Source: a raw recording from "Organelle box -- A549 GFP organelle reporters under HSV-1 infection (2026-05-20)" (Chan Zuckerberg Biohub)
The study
Live A549 human lung adenocarcinoma cells, each well carrying one GFP-tagged organelle marker, are filmed uninfected or infected with mCherry-tagged herpes simplex virus 1 (MOI 3) on a spinning-disk confocal. The collection allows organelles to be compared with and without infection.

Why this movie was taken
It is one uninfected control field (well A5) of the RPL36 set, which has 9 control fields and 16 infected ones (well B5). Top left: GFP-tagged RPL36, a ribosome marker, as a maximum projection that may not span the cells' whole depth. Top right: label-free phase, reconstructed from brightfield, one plane. Bottom left: the virus's mCherry channel, one plane; no virus was added here, so it serves as a background reference. Bottom right: Hoechst (DNA), one plane. There are 8 frames, every 3 h from 0 to 21 h, timed from virus addition to the infected wells. Scale 0.349 µm per pixel. Cells can move, divide or detach unseen between frames. Fluorescence is reduced in size, shown at fixed contrast with gamma 0.7, and can saturate; bleaching, drift and focus are uncorrected. Fields of one well may overlap and are not independent replicates.

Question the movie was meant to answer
Without virus, how do the ribosome marker's distribution and brightness, the nuclei and the cell layer behave over 21 h?

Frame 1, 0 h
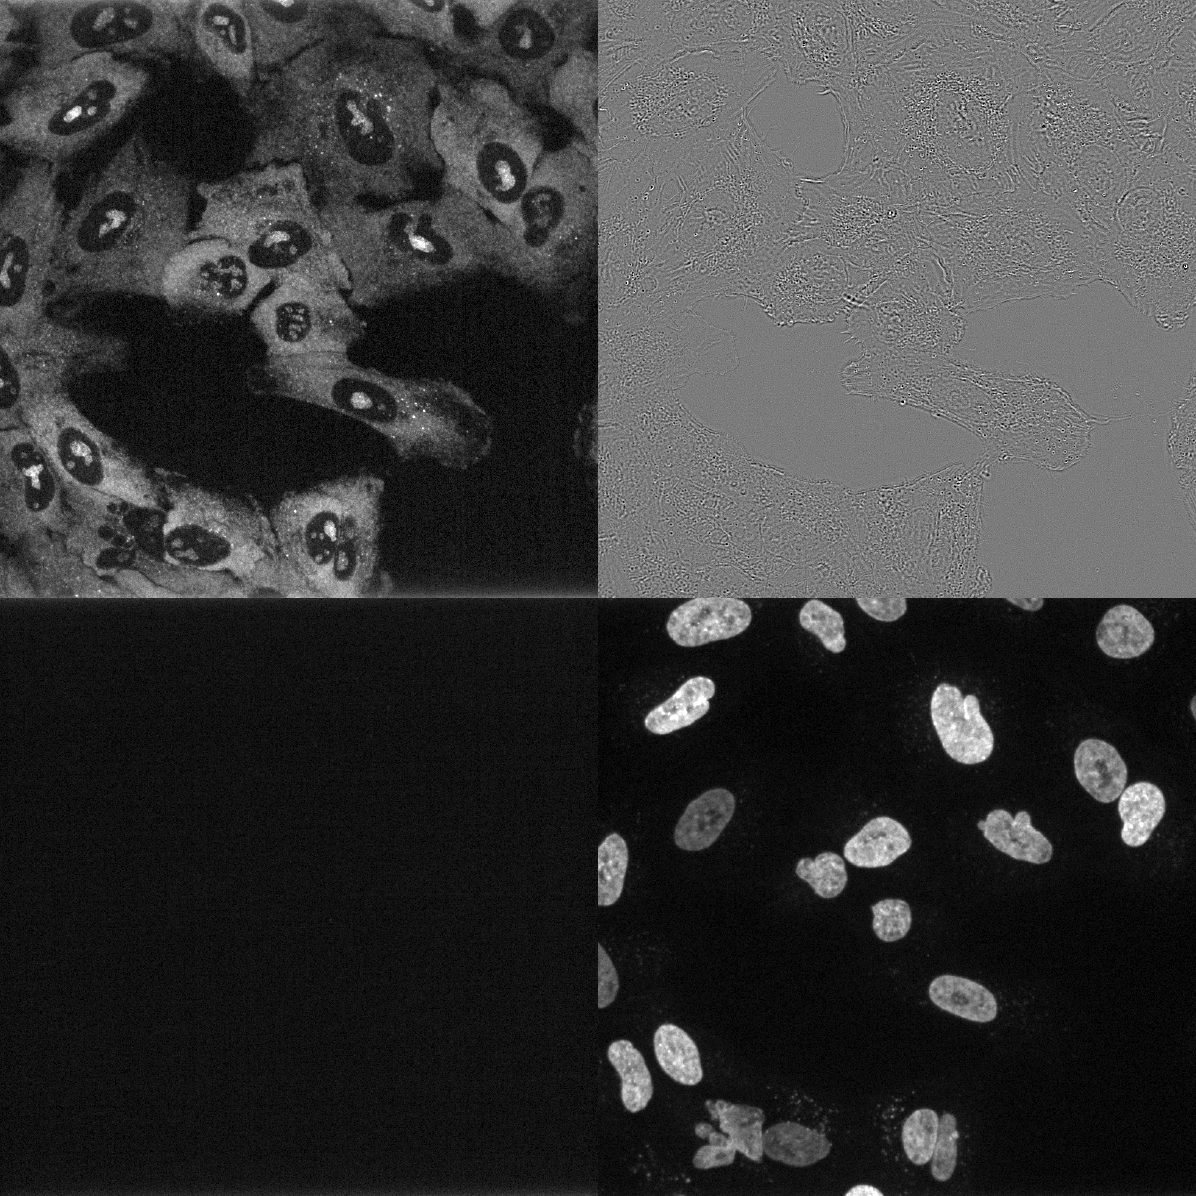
RPL36 is a protein of the large ribosomal subunit, so its GFP tag follows ribosomes from birth to use. It is made in the cytoplasm, imported into the nucleus and built into pre-60S particles in the nucleolus, which are then exported to translate. The marker fits that cycle: it concentrates in one or a few nucleoli per nucleus, fills the cytoplasm and is scarce in the nucleoplasm, as expected if export is quick. Many nucleoli match Hoechst-poor holes, because they hold little DNA. HSV-1 is known to redistribute nucleolar proteins (PMC3019417), so this uninfected field shows what time, growth and imaging do alone; its mCherry channel is empty.

The A549 cells are attached and spread in an incomplete sheet, with free edges around bare gaps into which they could migrate or divide. No nucleus shows condensed mitotic chromosomes. Two adjacent central cells have small nuclei with several small nucleoli, perhaps daughters of a recent division whose nucleoli have yet to fuse. Several nuclei are lobed, and one cell at the lower edge has a fragmented nucleus pressed against a neighbour's Hoechst-dim one, so abnormal nuclear shape exists without virus. Nearby, two nuclei lie closely apposed, in one binucleate cell or two crowded ones. Bright perinuclear RPL36 puncta in some cells may be lysosomes or tag aggregates; this frame cannot tell.

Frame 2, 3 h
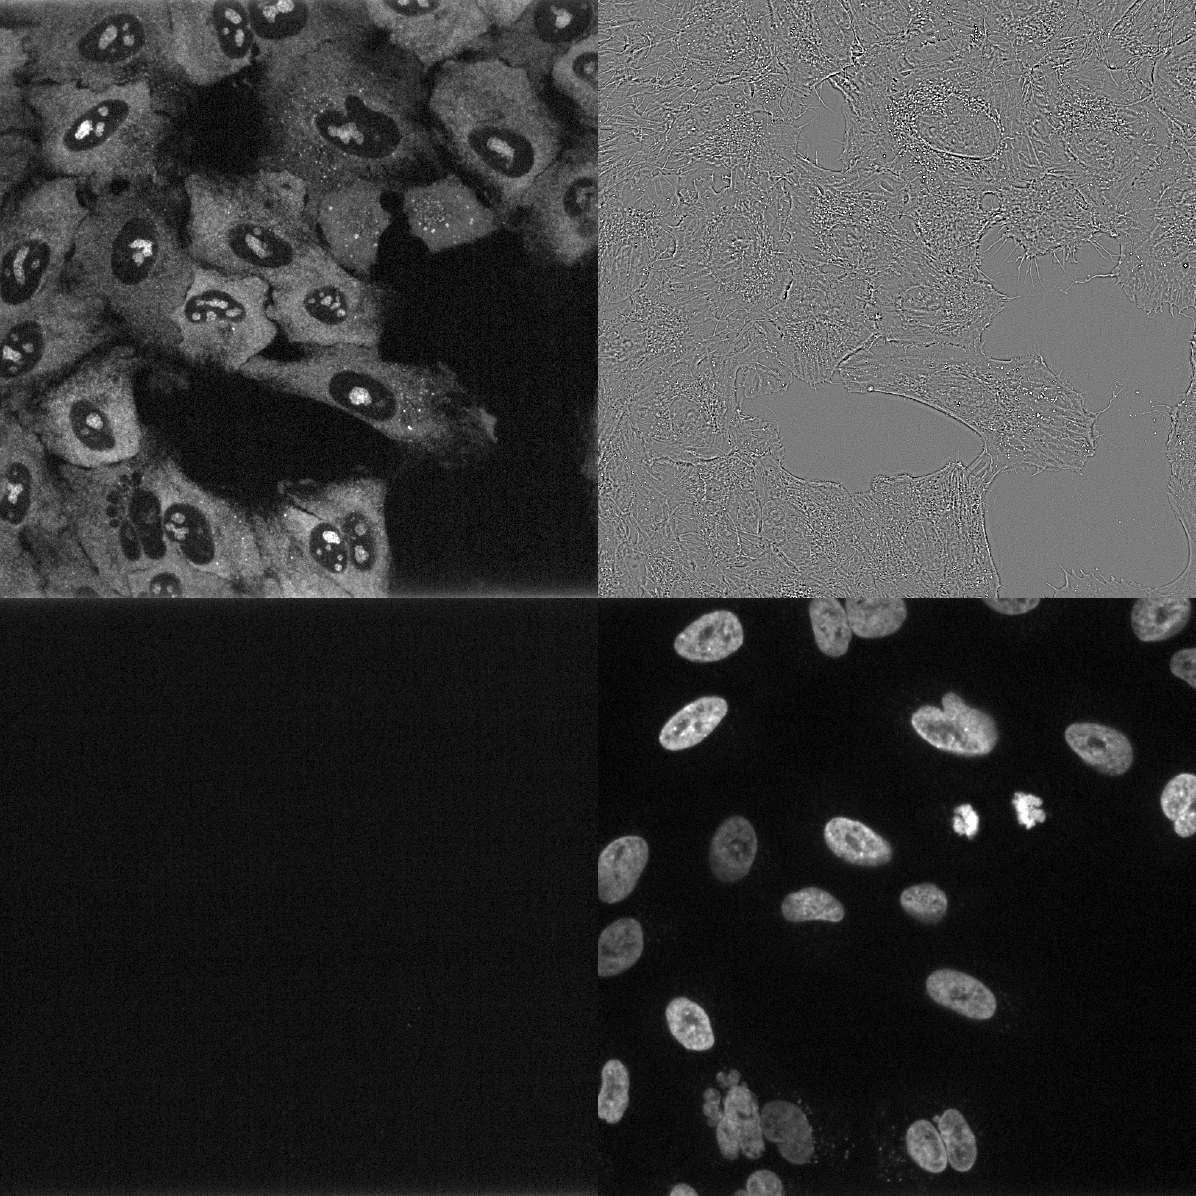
One cell is completing mitosis. Two small, condensed chromatin masses now lie in separate RPL36-filled daughters, most likely from the lobed-nucleus cell right of centre, which has no interphase counterpart there. Neither daughter has a full nucleolus or a ribosome-poor nucleoplasm, but RPL36 is not uniform: fine foci and a few larger dots lie on and around the chromatin, two to three times denser there than in the cytoplasm and clearest in the daughter farther from the centre. These may be prenucleolar bodies, which are known to assemble at the chromosome periphery (PMC4032110), or clumped tag. CDK1 and cyclin B keep rRNA transcription off from prometaphase to telophase (PMC4449194), so the cell is probably gathering nucleolar material before synthesis resumes. The daughters occupy less ground than their likely mother, and the adjoining gap has enlarged upward, with retraction-fibre-like spikes along one edge.

Elsewhere, cells have advanced into the upper and lower-left gaps. Of the two suspected daughters, one now has larger, more elongated nucleoli and a smoother nucleus, consistent with post-mitotic maturation, while the other still has several small nucleoli. The cell with the fragmented nucleus persists with ordinary cytoplasmic RPL36, which argues against rapid apoptosis. The mCherry channel remains at background.

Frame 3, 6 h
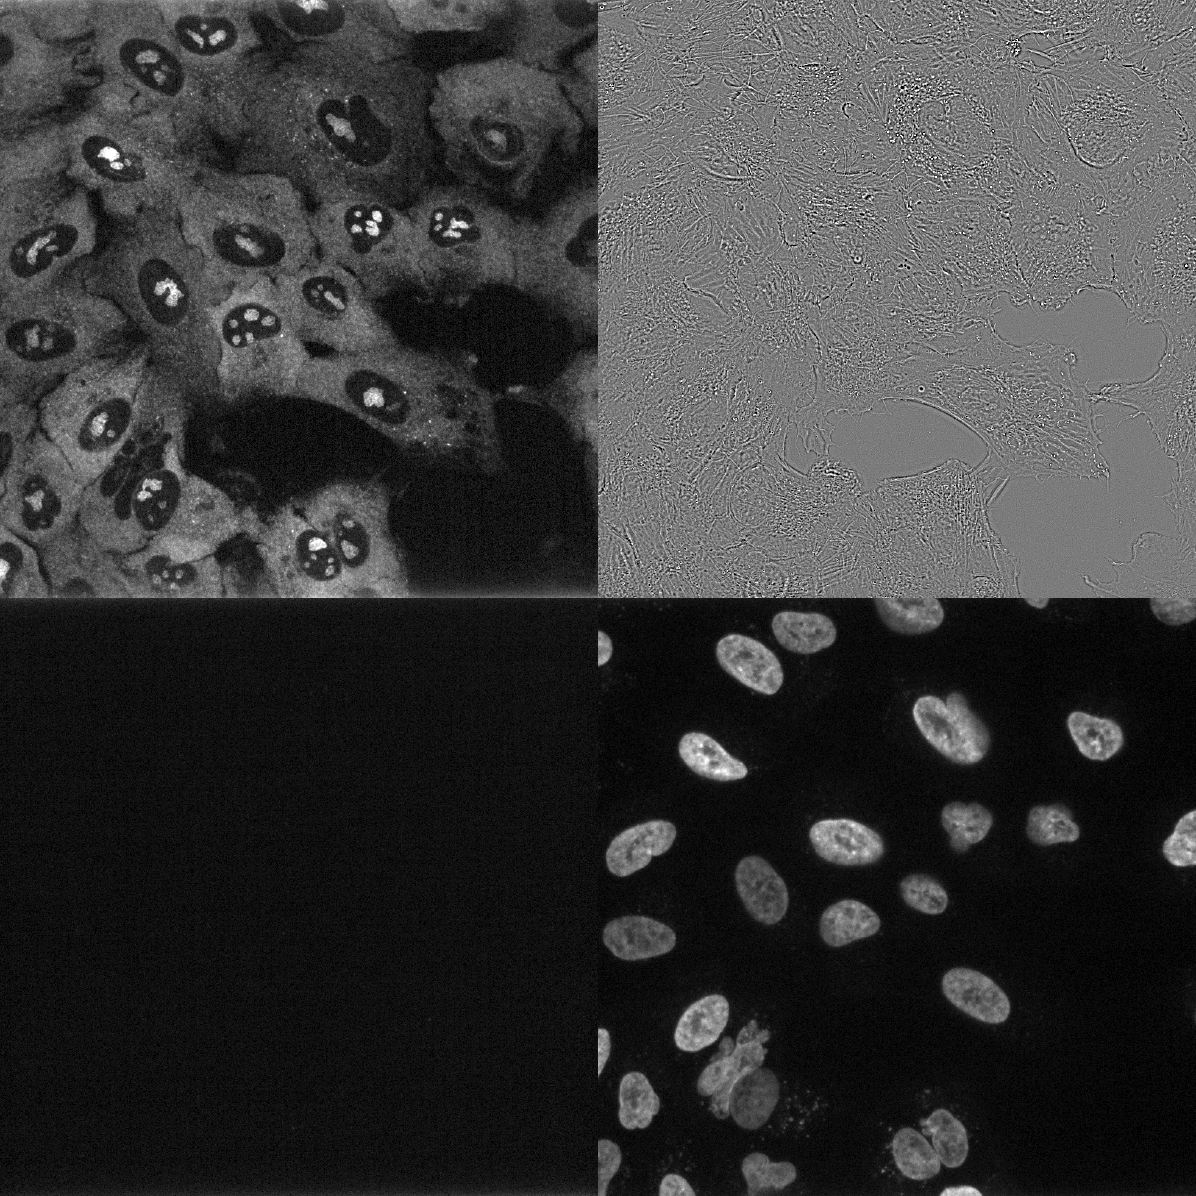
The mitotic pair has returned to interphase and restarted ribosome assembly. Both daughters have decondensed, still irregular nuclei, and RPL36 has moved from a diffuse distribution into several nucleoli, among the brightest in the field, with ribosome-poor nucleoplasm around them. This fits renewed nuclear import and rRNA transcription at multiple rDNA clusters, with the nucleoli not yet fused. The daughters have spread and met, sealing the cleft between them.

The sheet is closing: the upper gap is filled and the lower-left and right gaps are smaller, with a thin process now crossing the right one. Migration and spreading explain most of this.

The earlier suspected daughters do not mature steadily: the one with elongated nucleoli now has several round ones and its neighbour fewer, so nucleolar number is a poor clock of age. The upper-right cell has drawn in, with a smaller nucleus and dimmer nucleolar RPL36, possibly entering mitosis, though its chromatin is not condensed. The fragmented nucleus persists; mCherry stays at background.

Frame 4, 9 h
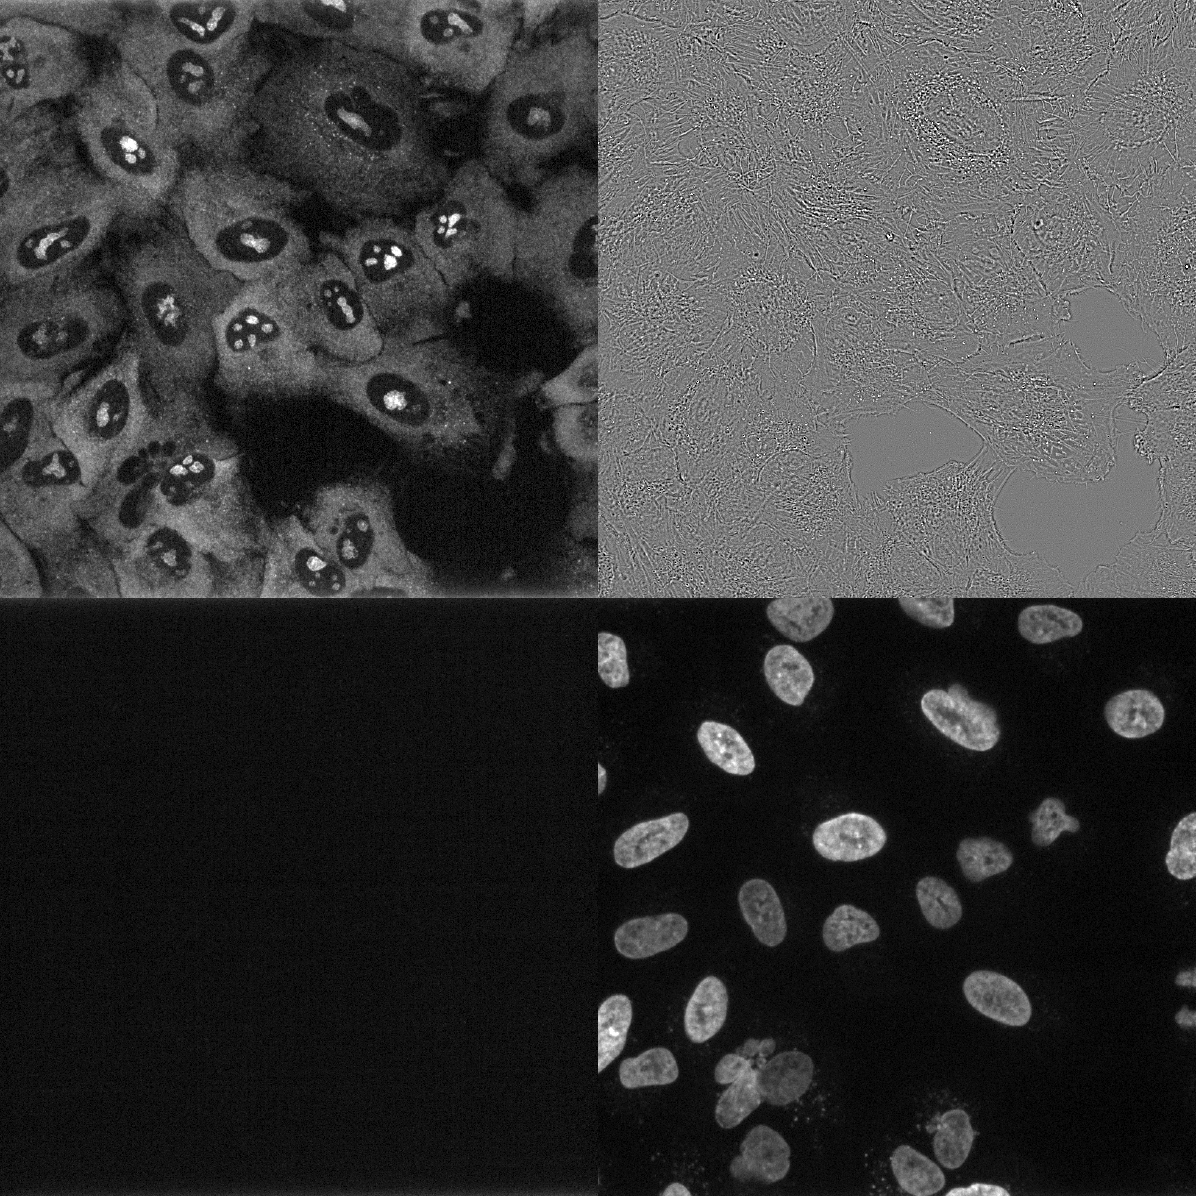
Closure of the sheet continues, mainly by migration and spreading: all three gaps have shrunk as cells advance from several sides, including from the right field edge, where a ribosome-rich cell with two small chromatin bodies has entered. The edge cuts it off, so its nucleus could be lobed or recently divided.

The upper-right cell has spread again, with a larger, rounder nucleus and an intact nucleolus. That weakens the earlier suggestion that it was entering mitosis; temporary retraction fits better.

Both mitotic daughters keep bright, multiple nucleoli, so renewed ribosome assembly persists. Their nuclei diverge in shape, however: one keeps its size and a fairly smooth outline, while the other has become more deeply lobed with a slightly smaller profile, perhaps from uneven envelope reassembly or cytoskeletal force.

The fragmented nucleus has rearranged its lobes, which still exclude RPL36, suggesting they keep a working nuclear envelope, but show no bright nucleoli. The Hoechst-dim nucleus pressed against it has several bright ones, so the lack belongs to that nucleus and not to its surroundings. RPL36 elsewhere keeps its pattern, and mCherry stays at background.

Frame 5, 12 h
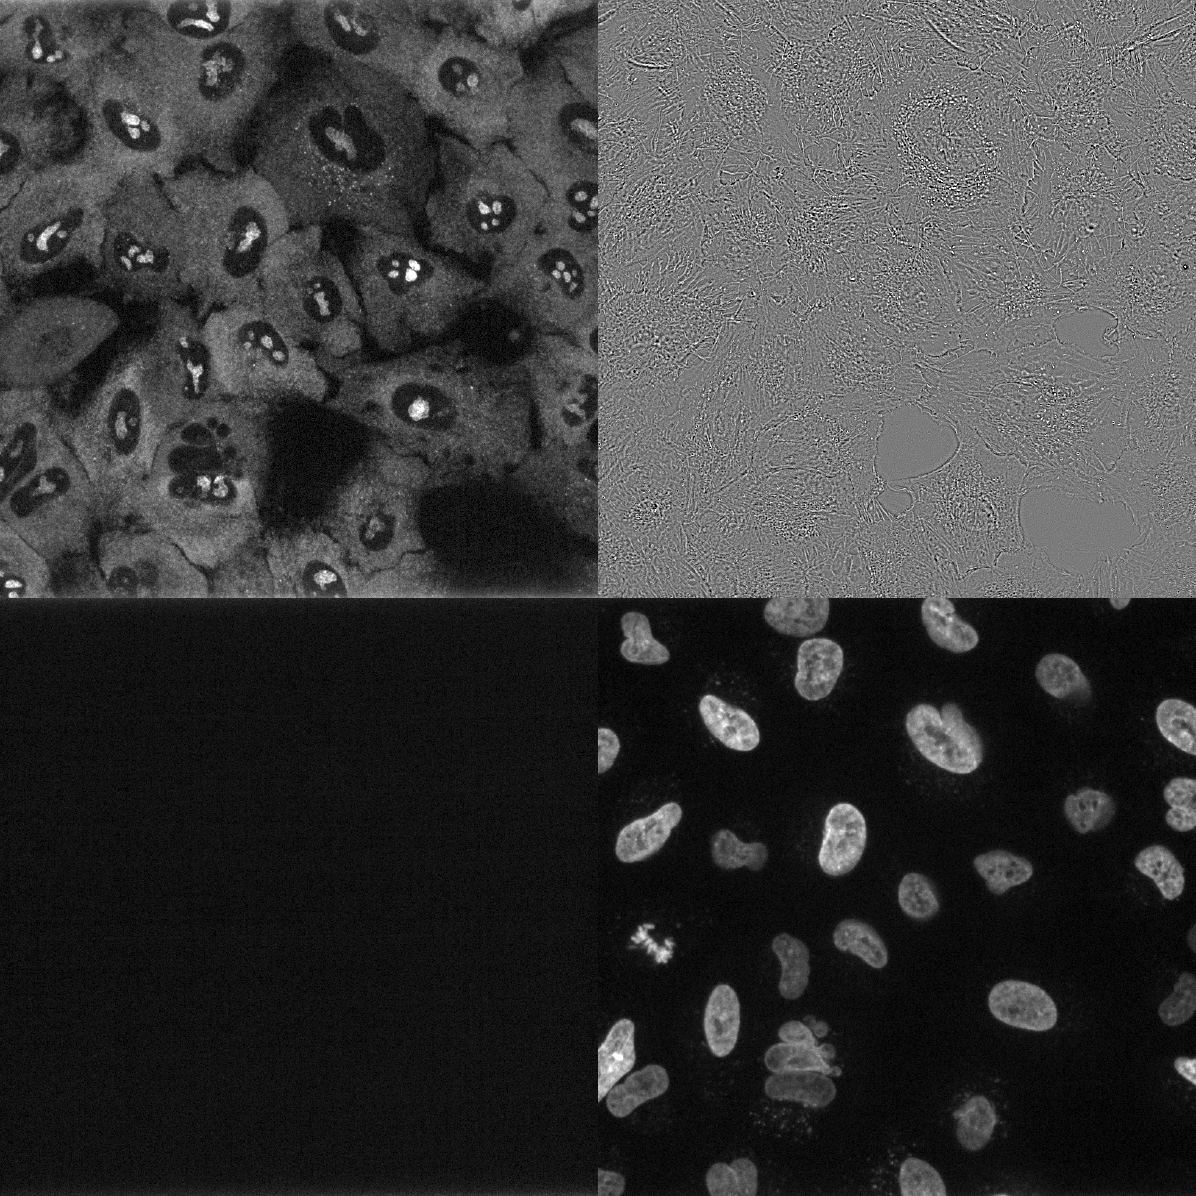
The uninfected layer is still cycling. The left-hand cell has entered mitosis: its interphase nucleus and nucleolus are gone, leaving irregular, condensed chromosomes, probably in prometaphase. RPL36 now fills the region that had excluded it, as expected once the nuclear envelope breaks down. Only a faint dark patch remains, where packed chromosomes leave less room for ribosomes. The cell has narrowed and opened clefts beside its neighbours.

A cell to its right has probably divided unseen: two small, bent nuclei now lie where one oval nucleus was, both with bright RPL36 in nucleoli. All three share unusually weak Hoechst, and each new nucleus holds about 60% of the old one's signal, which favours division over migration. Three hours is then enough for mitosis and nucleolar reassembly.

The earlier daughters have moved apart, keeping bright, multiple nucleoli. The deeply lobed nucleus has rounded up, so its lobing was temporary and argues for cytoskeletal force over an envelope defect. Near the lower edge, the two nuclei that had stayed closely apposed have also separated, to about 28 µm between centres, so they more likely belong to two cells than to one binucleate cell.

All three gaps shrank further as cells advanced. The fragmented nucleus persists, rearranged; mCherry stays at background.

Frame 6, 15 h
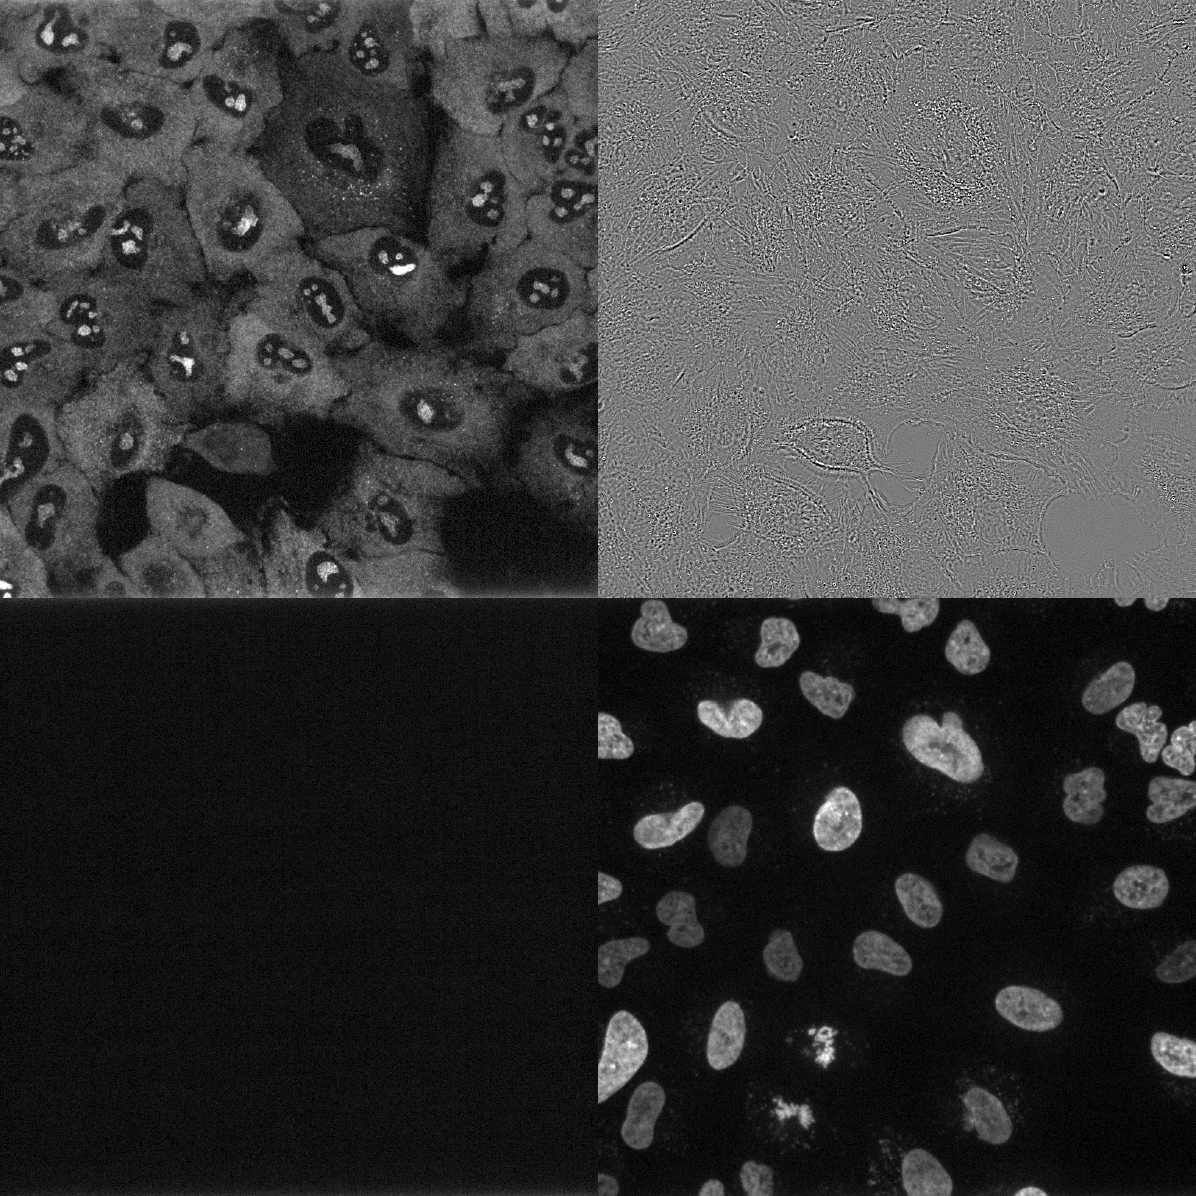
The cell with the fragmented nucleus and the neighbour pressed against it have most likely both entered mitosis. Both interphase nuclei are gone, and two separate, narrowed cells each hold ragged, condensed chromatin, with ring-like pieces in the upper one. Scattered, irregular chromosomes fit prometaphase better than the compact masses of the 3 h daughters, and a single division would leave the second nucleus unaccounted for. RPL36 fills both cells without nucleoli, so ribosome assembly is probably paused; it is about 10% weaker over the chromatin, and a faint ring of exclusion in the lower cell probably marks its chromosomes. A fragmented nucleus thus need not prevent entry into mitosis here.

The left-hand cell, in mitosis at 12 h, has apparently become two interphase cells with multiple bright nucleoli, supporting three hours as enough to exit mitosis and resume ribosome assembly. At the right edge, two small, lobed, adjacent nuclei with several nucleoli lie near where one larger nucleus was, perhaps another unseen division.

Rounding of the mitotic cells has reopened bare ground around them, while the small gap on the right has closed. mCherry stays at background.

